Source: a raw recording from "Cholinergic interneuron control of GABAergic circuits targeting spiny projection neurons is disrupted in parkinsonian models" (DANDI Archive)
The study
The authors examine how striatal cholinergic interneurons, which release acetylcholine, influence GABAergic circuits acting on spiny projection neurons, in healthy mice and in mouse models of Parkinson's disease.

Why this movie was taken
It is one of many repeated trials, collected to measure electrically evoked acetylcholine release in control and Parkinson's-model mice. This is a control male C57BL/6 mouse (mouse 3 of its group, slice 1, field 4, trial 1); the striatum is in a live 280 µm sagittal brain slice. GRAB-ACh3.0, a membrane sensor that brightens when it binds extracellular acetylcholine, is imaged by two-photon microscopy (920 nm). Left: fluorescence, fixed contrast. Right: dF/F against the 3 s before the pulse, black -20% to white +150%. A single electrical pulse is logged at 4.95 s, from a bipolar electrode outside the field. The clip runs 0 to 8.425 s, 165 frames (about 19.5 per second). The scanned disc is 50 µm across; black corners and central dot are unscanned. Smoothing over 3 frames and in space blurs fast or fine changes; fine flicker is photon noise. Motion and bleaching are uncorrected. Drug condition for this trial is not given here; no structure is labelled.

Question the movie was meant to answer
Does sensor fluorescence change around a single electrical pulse in this field and, if so, when, where and for how long?

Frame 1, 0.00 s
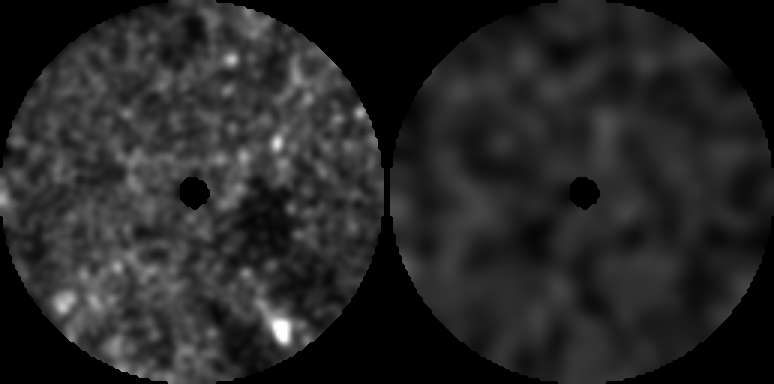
Striatal neuropil fills this 50 µm disc: a dense felt of fine dendrites and axons whose membranes carry GRAB-ACh3.0, a sensor built on a muscarinic receptor. In the striatum, acetylcholine comes mainly from sparse cholinergic interneurons, a small fraction of the neurons, whose axons branch into a dense plexus (PMC8878708). Many of these interneurons fire spontaneously in slices, while acetylcholinesterase breaks the transmitter down quickly, so ambient levels reflect a balance of release and breakdown. The electrode's single pulse should depolarize cholinergic axons directly, and the sensor will test whether acetylcholine then rises here, how widely, and how quickly it is cleared.

For now the tissue is at rest, almost 5 s before the pulse. The sensor's resting fluorescence outlines a fine-grained mesh, with a few bright spots that may be strongly expressing processes or autofluorescent material. Darker gaps, the largest roughly 9 by 20 µm, are probably cell bodies, vessels or fibre bundles with little sensor membrane. The dF/F map averages about 5% above its pre-pulse reference, and its faint mottling fits photon noise, so no local release event stands out. A flat map does not mean acetylcholine is absent: steady tonic occupancy of the sensor would be hidden in the baseline.

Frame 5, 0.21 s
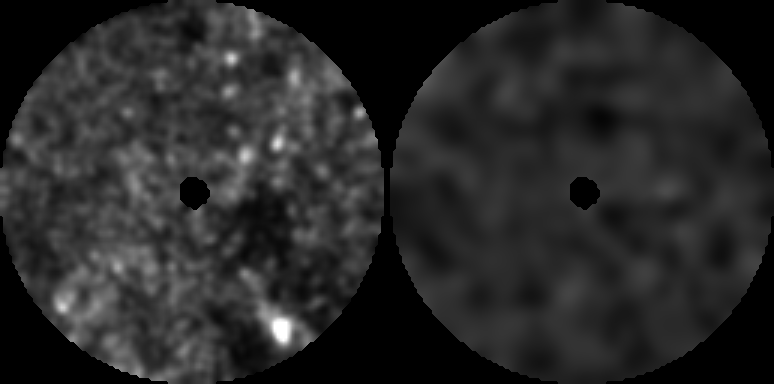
Acetylcholine in this patch of striatum shows no detectable local release over these 0.2 s, so the neuropil is still in its unstimulated state. Faint dF/F patches shift from frame to frame without spreading or building up over the field, as photon noise would. The whole field sits about 5-7% above its pre-pulse reference; other recordings of the study also begin several percent high and settle, so early bleaching is likelier than a raised acetylcholine tone, though tone cannot be excluded. If cholinergic axons here are firing spontaneously, which is common in slices, the release is either too small or too local to stand out from this noise, or it is cleared too quickly. Pauses between spikes would look the same.

The brightest sensor-bearing spots and the large dark gap keep their places, so these are lasting features of the tissue and not brief puffs of transmitter. The field shows no obvious drift, which makes this a usable, if slowly declining, baseline for judging the pulse, still more than 4.7 s away.

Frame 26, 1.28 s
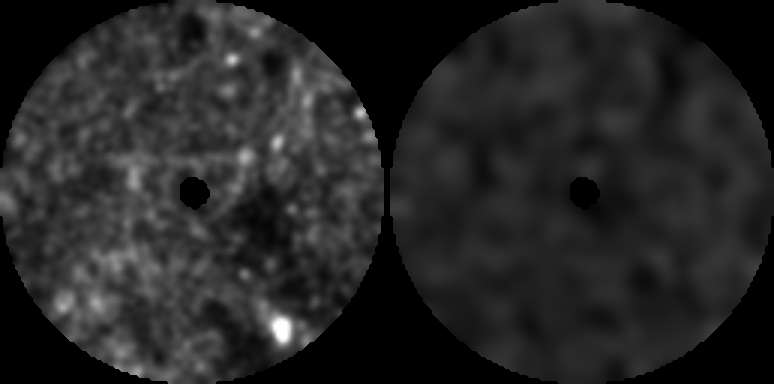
Acetylcholine around these processes shows no field-wide rise over about one second of rest. One local candidate appears at the edge of the field: the sensor there jumps to nearly 40% dF/F at 0.72 s, falls to about half that by 0.92 s and nears its surroundings by about 1.0 s. A quick rise and slower fade over a few micrometres is what a small spontaneous release would look like, and it is the largest local excursion so far. It is still a single event at the rim, where noise is greater, so release is possible but not established. Because the dF/F reference is taken from about 1.95 to 4.95 s, the average of about 3-4% above zero means the resting signal is slowly falling, probably through bleaching, though a small drop in acetylcholine tone would look the same.

A thin, straight process, probably a dendrite or axon, can be traced across the neuropil through the interval, most easily at 1.13 to 1.28 s. It has no matching streak in dF/F, so its visibility probably reflects sensor-bearing membrane, not acetylcholine binding along it.

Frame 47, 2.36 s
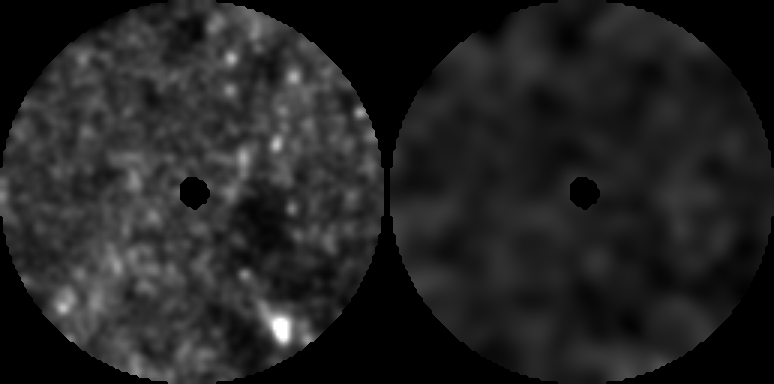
Acetylcholine in this patch stays at its resting balance for another second: no rise in sensor signal spreads or persists, and the faint patches that come and go fit noise. The field average settles from about 3% to near zero between 2.1 and 2.3 s, a small fall that bleaching, a slight focus change or a minor drop in tone could cause. Synchronous firing of many cholinergic axons would be expected to brighten much of the neuropil together, and nothing like that appears. Scattered, unsynchronised spikes could still go undetected. From 1.95 s the frames fall inside the dF/F reference window, so a near-zero average is partly built in from here; only departures from it are informative.

The straight process noted at 1.28 s stays brighter than its flanks throughout, and a short oblique process beside the large dark gap is also traceable through most of the interval, so both are more likely real dendrites or axons than chance noise. Neither shows a consistent dF/F streak, so their visibility probably reflects sensor-bearing membrane, not local release.

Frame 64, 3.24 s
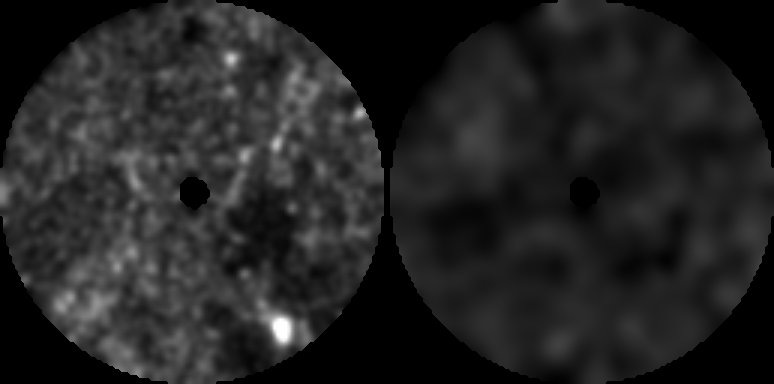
Acetylcholine in this patch of striatum remains at its resting level, with no sustained field-wide rise in sensor signal by 3.24 s. The one new candidate is a faint brightening several micrometres wide, away from the large dark gap, which reaches about 20% dF/F in the last frame after a weak build-up from about 3.1 s. The build-up is partly expected of three-frame smoothing, and the patch lies beside a similarly sized dimming. Noise or a small focus shift is therefore a fair explanation, though a small spontaneous release cannot be excluded unless later frames show how it fades.

The short oblique process beside the dark gap stays traceable in most frames. At 3.24 s it lines up with a bright spot and a faint streak beyond, so these may be parts of one longer dendrite or axon lying near the focal plane. The alignment has no matching dF/F streak, so it probably reflects where sensor-bearing membrane lies, not acetylcholine binding along it.

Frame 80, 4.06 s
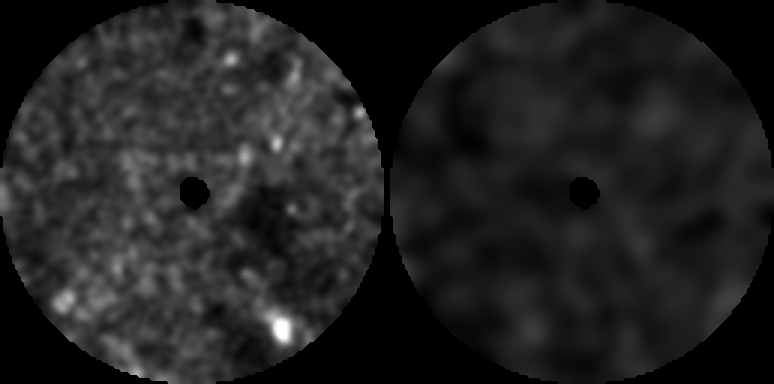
Acetylcholine in this patch stays at its resting balance, now less than a second before the pulse. The weak brightening seen at 3.24 s still holds about two-thirds of its size at 3.39 s and is gone by 3.49 s. A fade over roughly 0.2 s is not too quick for this sensor, whose evoked signals in other fields of this study fall with time constants of about 0.2-0.4 s, so its speed does not decide between spontaneous release and noise. Its size, little beyond the dips of opposite sign elsewhere, leaves it unproven. Later faint patches appear elsewhere, and none grows or lasts. Scattered release below this noise is still possible, but synchronous activity across many cholinergic axons is not evident.

The oblique process beside the dark gap and the bright spots in line with it keep their places, and the streak beyond them reappears at 3.80 s. That modestly strengthens the idea of one longer dendrite or axon passing in and out of focus, with no matching dF/F streak to suggest acetylcholine binding along it.

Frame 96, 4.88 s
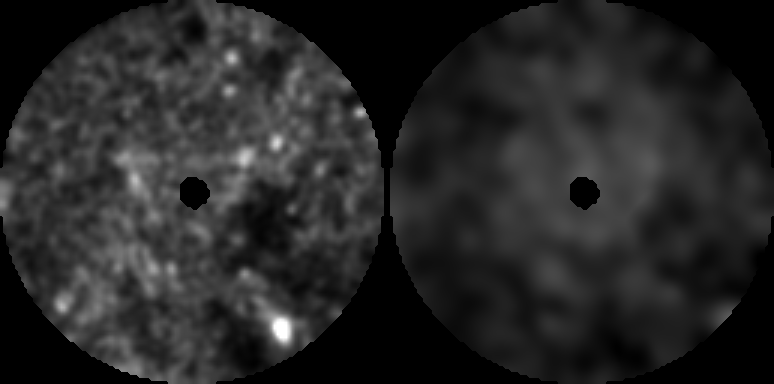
Acetylcholine stays at its resting balance through 4.83 s. The sensor then brightens broadly at 4.88 s, by perhaps 20-25% in dF/F around the centre of the field, falling to nothing at the rim; the central rise is well beyond the earlier flicker. This is probably the first trace of the evoked response: many cholinergic axons depolarizing together would raise acetylcholine across much of the neuropil, unlike a puff from one release site.

The rise appears just before the logged pulse, but the three-frame smoothing mixes in the next raw frame, which spans the pulse, so it is not good evidence for spontaneous release. Its centring on the unscanned dot also need not mark a source. If the laser spirals inward, the centre is sampled last in each frame and would show the response first, and other fields of this study, from other slices and mice, begin at the centre in the same way. A hotspot that happened to sit in mid-field each time is much less likely than scan order. Later frames should show whether the rise fills the field and decays slowly.

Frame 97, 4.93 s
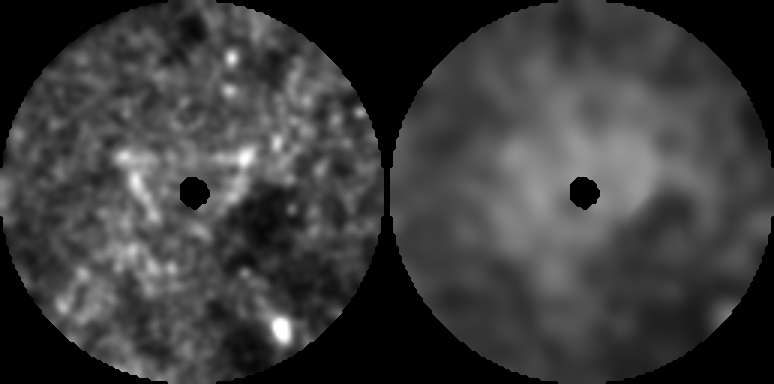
Acetylcholine is now rising across nearly the whole patch, which strengthens the reading of 4.88 s as the start of the evoked response. Within one frame the sensor climbs from about 25% to roughly 70-80% dF/F around the centre, and the outer neuropil, near zero before, reaches perhaps 20-30%. A rise this fast and wide fits many cholinergic axons releasing together, probably driven directly by the pulse, better than diffusion from one site. Three-frame smoothing still accounts for its appearance just before the logged time, and inward scanning could produce the centre-to-edge gradient.

Several processes flanking the centre brighten in raw fluorescence, as expected if acetylcholine is binding sensor on their membranes. They need not be the releasing axons. The response stops sharply at the large dark gap, which rises much less. That fits a cell body, vessel or fibre bundle with little responsive sensor membrane, and argues against a uniform light artefact.

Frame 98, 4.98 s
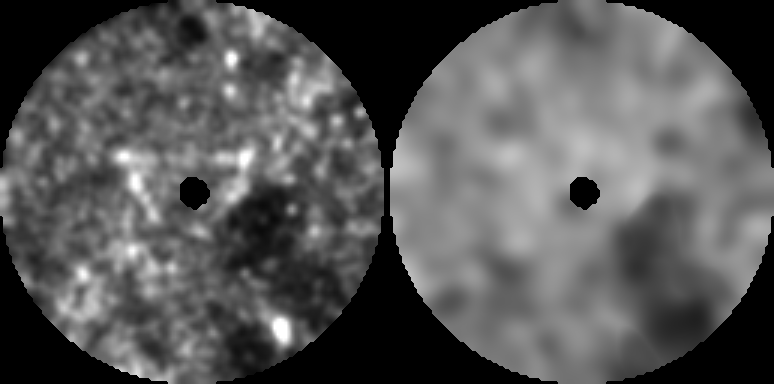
Acetylcholine has now risen throughout the neuropil. The outer tissue, at only 20-30% dF/F one frame ago, jumps to roughly 65%, while tissue around the centre gains much less and reaches about 85%, so the difference between them is more than halved. That rapid narrowing of the gradient within about 50 ms weakens the idea of a central hotspot. It fits near-simultaneous release from many cholinergic axons, with inward scanning and frame smoothing probably producing the apparent centre-first spread. Diffusion from one source would be expected to leave a lasting gradient.

The large dark gap and the dark area beyond it, toward the edge of the field, remain much dimmer, at roughly 5-35%, and a smaller dark gap near the opposite edge also lags. This strengthens the view that these regions hold little responsive sensor membrane; some of their signal may be blur from neighbours, and the map also damps dim tissue. Brighter patches of a few micrometres reach perhaps 100%, but one frame cannot separate local release sites from noise or uneven sensor expression. No field-wide decline is visible yet, so clearance cannot be judged.

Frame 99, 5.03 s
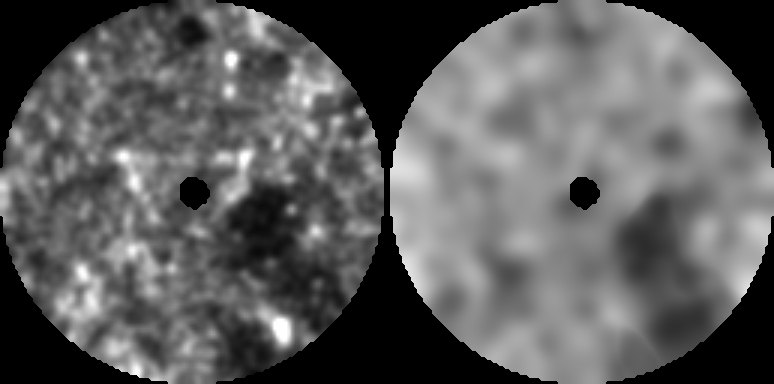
Acetylcholine signalling in this patch is at its peak: the steep field-wide rise of the previous two frames has slowed to a small change, with most neuropil at roughly 65-90% dF/F. This fits a brief, synchronous burst of release from many cholinergic axons, with no sign of continuing build-up. GRAB-ACh3.0 reports bound transmitter and dims with a lag, so a peak does not show that free acetylcholine is still high; acetylcholinesterase and diffusion may already be clearing it.

The flat average hides opposite changes. Neuropil near the rim climbs from about 65% to 80%, with patches near 115%, while tissue around the centre falls from about 87% to 75%. The centre is probably further along in the response because of scan order, so its fall may be the first sign of sensor emptying. Smoothing makes these frames share data, so lasting local differences in release or sensor are unproven. The large dark gap stays near 15-35%, still consistent with little responsive membrane. A bright spot in line with the oblique process gains only about 15% while the process itself gains 70-80%, so the spot may be autofluorescent and may not belong to it.

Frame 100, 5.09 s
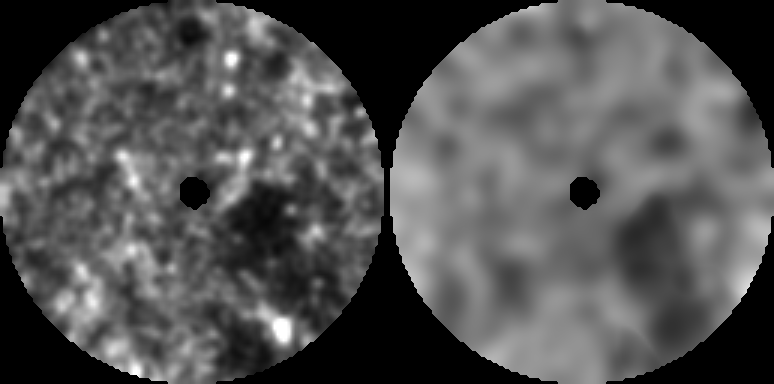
Acetylcholine unbinding from the sensor now appears to outpace new binding across the whole field: the neuropil dims from roughly 65-90% to perhaps 50-75% dF/F in about 50 ms. A short burst of release ending soon after the single pulse would do this, with acetylcholinesterase and diffusion probably lowering free transmitter so that sensor molecules empty. Free acetylcholine may have peaked earlier and fallen faster than the sensor shows.

The decline is field-wide, and the sensor-bearing processes and dark gaps keep their places, so a sideways shift is unlikely; a small focus change remains possible. Tissue around the centre is now dimmer than much of the rim, at about 57% against 68%. This continues the central fall of 5.03 s, and the reversed gradient again fits the centre being sampled later in each scan. The large dark gap changes little, as expected with little responsive membrane. One step cannot define a decay rate.

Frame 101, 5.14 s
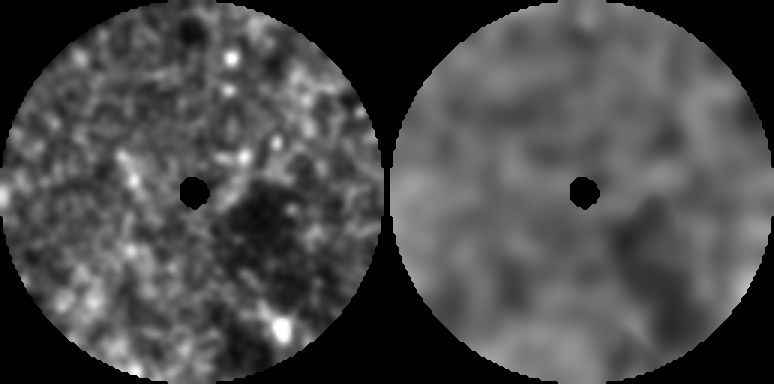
Acetylcholine keeps unbinding from the sensor across the whole patch: the neuropil falls from roughly 50-75% to perhaps 40-60% dF/F, a second consecutive drop of a little over 10%. This supports a brief burst of release now over, with acetylcholinesterase and diffusion probably removing free transmitter faster than any further release replaces it. In other striatal slices carrying this sensor, a compound that inhibits acetylcholinesterase prolongs the evoked signal (PMC13449880). The signal is still well above rest, so many sensor molecules remain occupied.

About a third of the peak is lost in about 100 ms, so the sensor itself can empty at least this fast in this tissue.

Patches along the rim stay brighter than the tissue around the centre, as later sampling of the centre would predict, though local differences in release, clearance or sensor could contribute. The large dark gap stays near 15-35% and stands out less as surrounding neuropil dims, consistent with little responsive membrane there.

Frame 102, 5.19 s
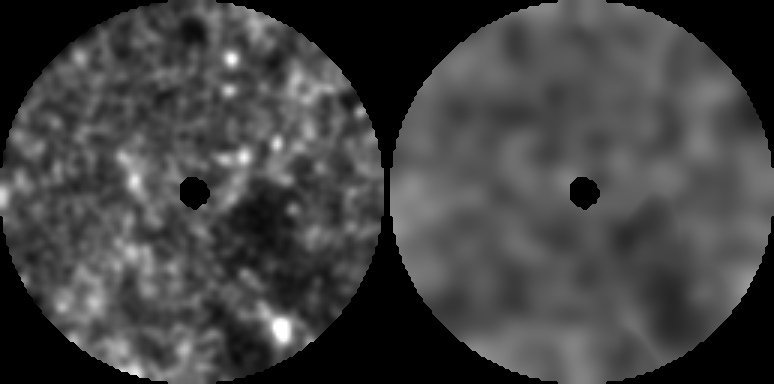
Acetylcholine continues to leave the sensor across the patch, a little more slowly: most neuropil falls from roughly 40-60% to perhaps 30-50% dF/F, a drop of about 9% after steps of about 12% and 11%. Slowing as the signal shrinks is what emptying of a pool of occupied sensors would look like once the burst of release has ended and acetylcholinesterase is removing free transmitter. Residual acetylcholine or a little further release could also slow it, and three smoothed frames cannot separate these.

Roughly half the peak is gone within about 150-200 ms, yet the neuropil remains clearly above rest. Some rim patches stay brighter, and dimmer patches a few micrometres wide persist between them. Neighbouring frames share data, so these are not yet evidence of local differences in release or clearance. The large dark gap stays low, near 10-30%, and its contrast with the surrounding neuropil fades mainly because the neuropil dims.

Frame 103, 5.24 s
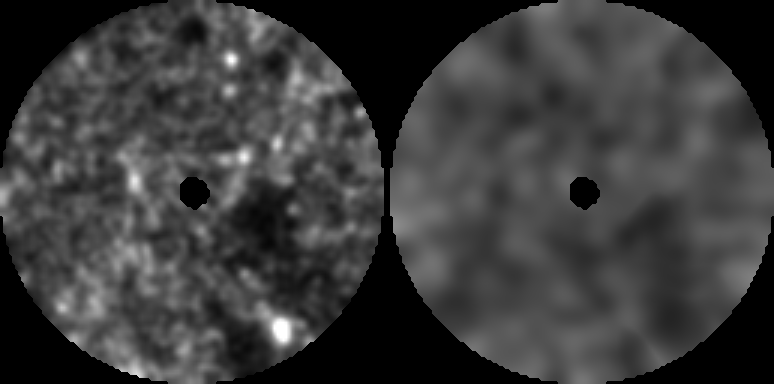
Acetylcholine is still leaving the sensor across the patch: most neuropil falls from roughly 30-50% to perhaps 20-40% dF/F, a step of about 8-10%. The smoothing windows at 5.09 and 5.24 s share no raw frames, so the loss of roughly half the signal between them is a real decline over about 150 ms. That pace fits a finished burst of release, with acetylcholinesterase probably keeping free transmitter low while occupied sensors empty. The remaining signal, still above rest, shows that recovery is incomplete; it cannot separate slow unbinding from residual acetylcholine.

The large dark gap also dims, to perhaps 10-20%, so its small signal follows the surrounding neuropil, as blur or sparse sensor membrane would. Its edge nearest the centre can still be made out. A few brighter patches near the rim persist, but uneven sensor response could explain them as well as local release.

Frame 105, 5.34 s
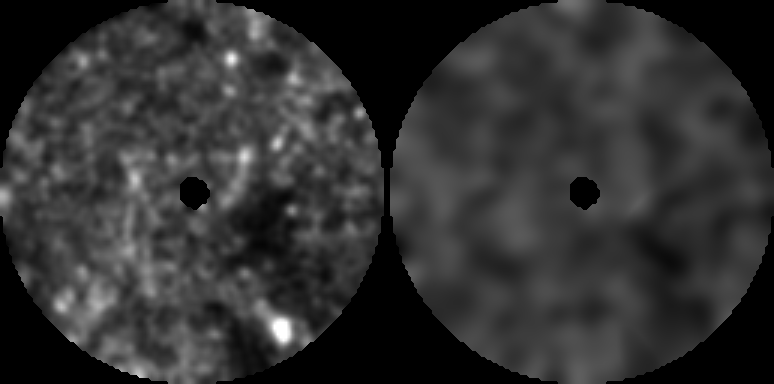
Acetylcholine keeps leaving the sensor across the patch, more gently now: over 100 ms most neuropil falls from roughly 20-40% to perhaps 12-27% dF/F, about 5-7% per frame against about 12% at the start of the decline. Loss that shrinks along with the remaining signal fits occupied sensors emptying after one brief burst, with acetylcholinesterase probably keeping free transmitter low. About a quarter of the peak remains some 0.4 s after the pulse, so neither renewed release nor full recovery is evident.

The bright rim patches have mostly faded into their surroundings, and rim and centre are nearly level. This weakens the case for lasting rim hotspots and fits scan timing, whose effect should shrink as the decay slows. A strip of the large dark gap now sits near or slightly below zero; with so few photons there, that is probably noise. A faint dF/F band near the oblique process is likewise too weak to show acetylcholine lingering along it.

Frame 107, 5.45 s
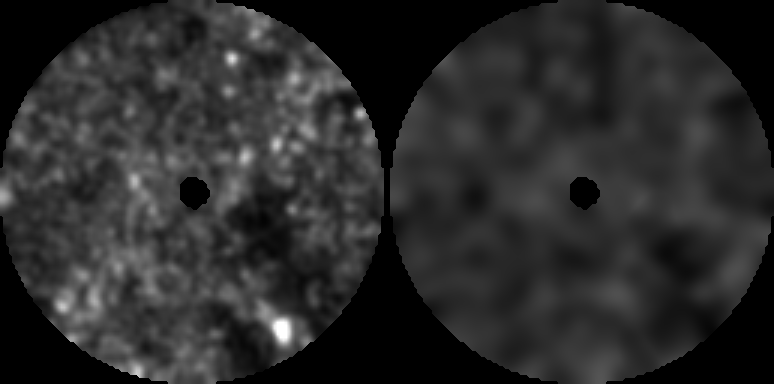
Acetylcholine continues to leave the sensor, and the patch is nearing its resting balance: most neuropil falls from roughly 12-27% to perhaps 4-17% dF/F in 100 ms, about 4% per frame. The loss is still shrinking with the signal, as expected if sensors keep emptying after one burst and acetylcholinesterase holds free transmitter low. Half a second after the pulse, the broad average is still about 10% above the reference, but single patches now overlap the flicker, so the end of recovery will be hard to time from any one place.

The processes flanking the centre become less distinct in raw fluorescence as the sensor on them loses acetylcholine, their contrast with nearby tissue falling along with the field. A dim spot a few micrometres wide, on the far side of the centre from the large dark gap, appears at 5.39 s and is still there at 5.45 s. These smoothed frames share data, so it does not establish faster local clearance. No renewed release is evident.

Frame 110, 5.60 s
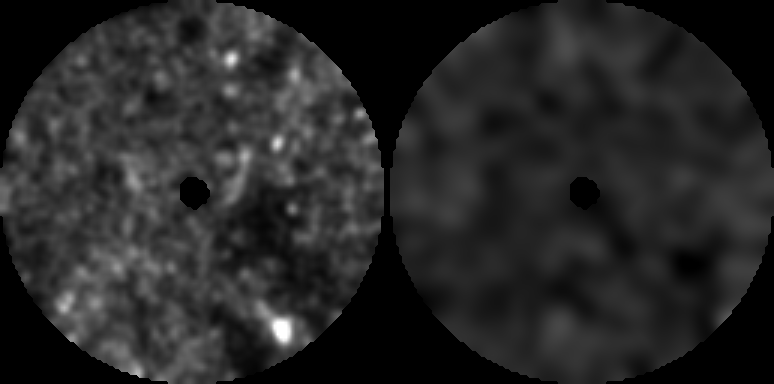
Acetylcholine has almost finished leaving the sensor: the field average falls from about 10% to about 5% dF/F over 150 ms, now only about 1-2% per frame. Recovery that flattens as it nears rest, with no second rise, fits a single burst of release whose transmitter has been cleared, probably by acetylcholinesterase and diffusion. The average still sits slightly above baseline 0.65 s after the pulse, from a few occupied sensors or residual acetylcholine, but in any one patch the remainder is comparable to the mottling.

The dim spot seen at 5.45 s has largely faded by 5.50 s, and another beyond the centre comes and goes between about 5.45 and 5.60 s, so noise explains them better than faster local clearance. The short process beside the large dark gap stays traceable while the sensor response is still falling, with no dF/F streak along it, so by now its visibility probably reflects resting sensor-bearing membrane.

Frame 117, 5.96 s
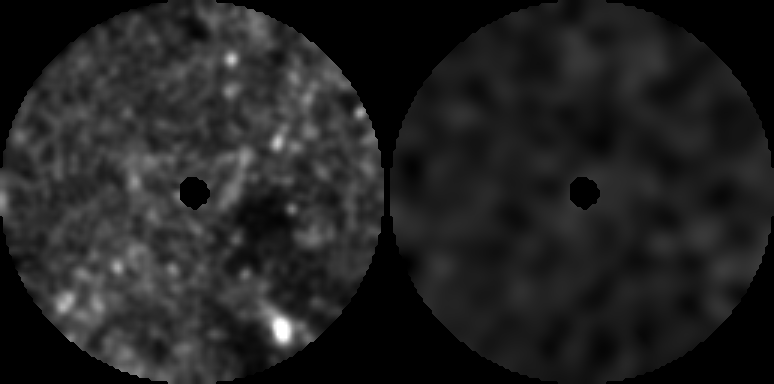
Acetylcholine signalling in this patch has returned to its resting balance: the last few percent of sensor signal fades by about 5.75-5.86 s, and by 5.96 s dF/F averages about 1% below its reference with only shifting mottling. The detectable response to the single pulse therefore lasted roughly 0.8 s, ending without a second rise. Because the sensor takes time to empty, acetylcholinesterase and diffusion probably cleared the free transmitter well before that.

No clear dip follows. The average lies where the slow pre-pulse decline of about 0.5% per second would put it, so the slight negative value probably reflects bleaching. A pause in cholinergic firing after a synchronous burst could lower ambient acetylcholine; a field-wide drop of more than about 2% should show, but a smaller one would be hidden, and tonic occupancy may be too low to reveal a pause at all.

A small negative patch near the large dark gap is gone by 5.75 s, as expected of noise where sensor is sparse. The short process beside the gap stays traceable after the response ends, confirming that its visibility does not depend on evoked acetylcholine.

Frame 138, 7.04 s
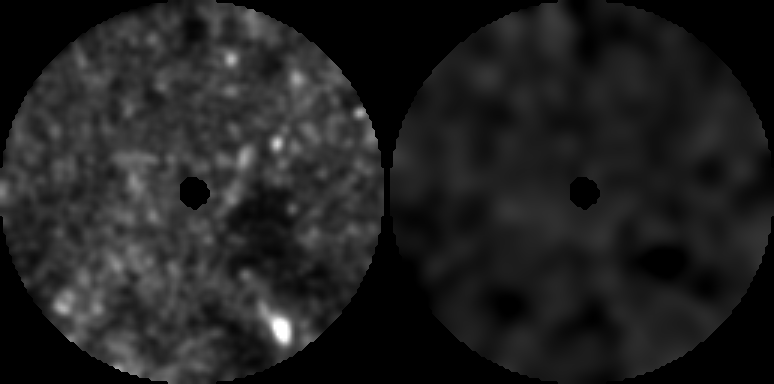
Acetylcholine stays at its resting balance for another second: dF/F averages about 1-2% below its reference, in line with the slow decline seen before the pulse, with no second field-wide rise up to about 2.1 s after the pulse. The burst therefore did not set off a synchronous rebound of release large enough to detect here, though scattered firing by cholinergic axons could have resumed unseen.

At 7.04 s a dark dF/F patch a few micrometres wide sits in the large dark gap, where a smaller one appeared around 6.9 s. With so little sensor fluorescence there, noise or slight movement explains it better than a local fall in acetylcholine. The rest of the neuropil shows no dip beyond the slow decline, so a pause in cholinergic firing is still neither shown nor excluded.

The processes flanking the centre keep their resting contrast with nearby tissue and show no matching dF/F streak, so nothing suggests acetylcholine binding along them now.

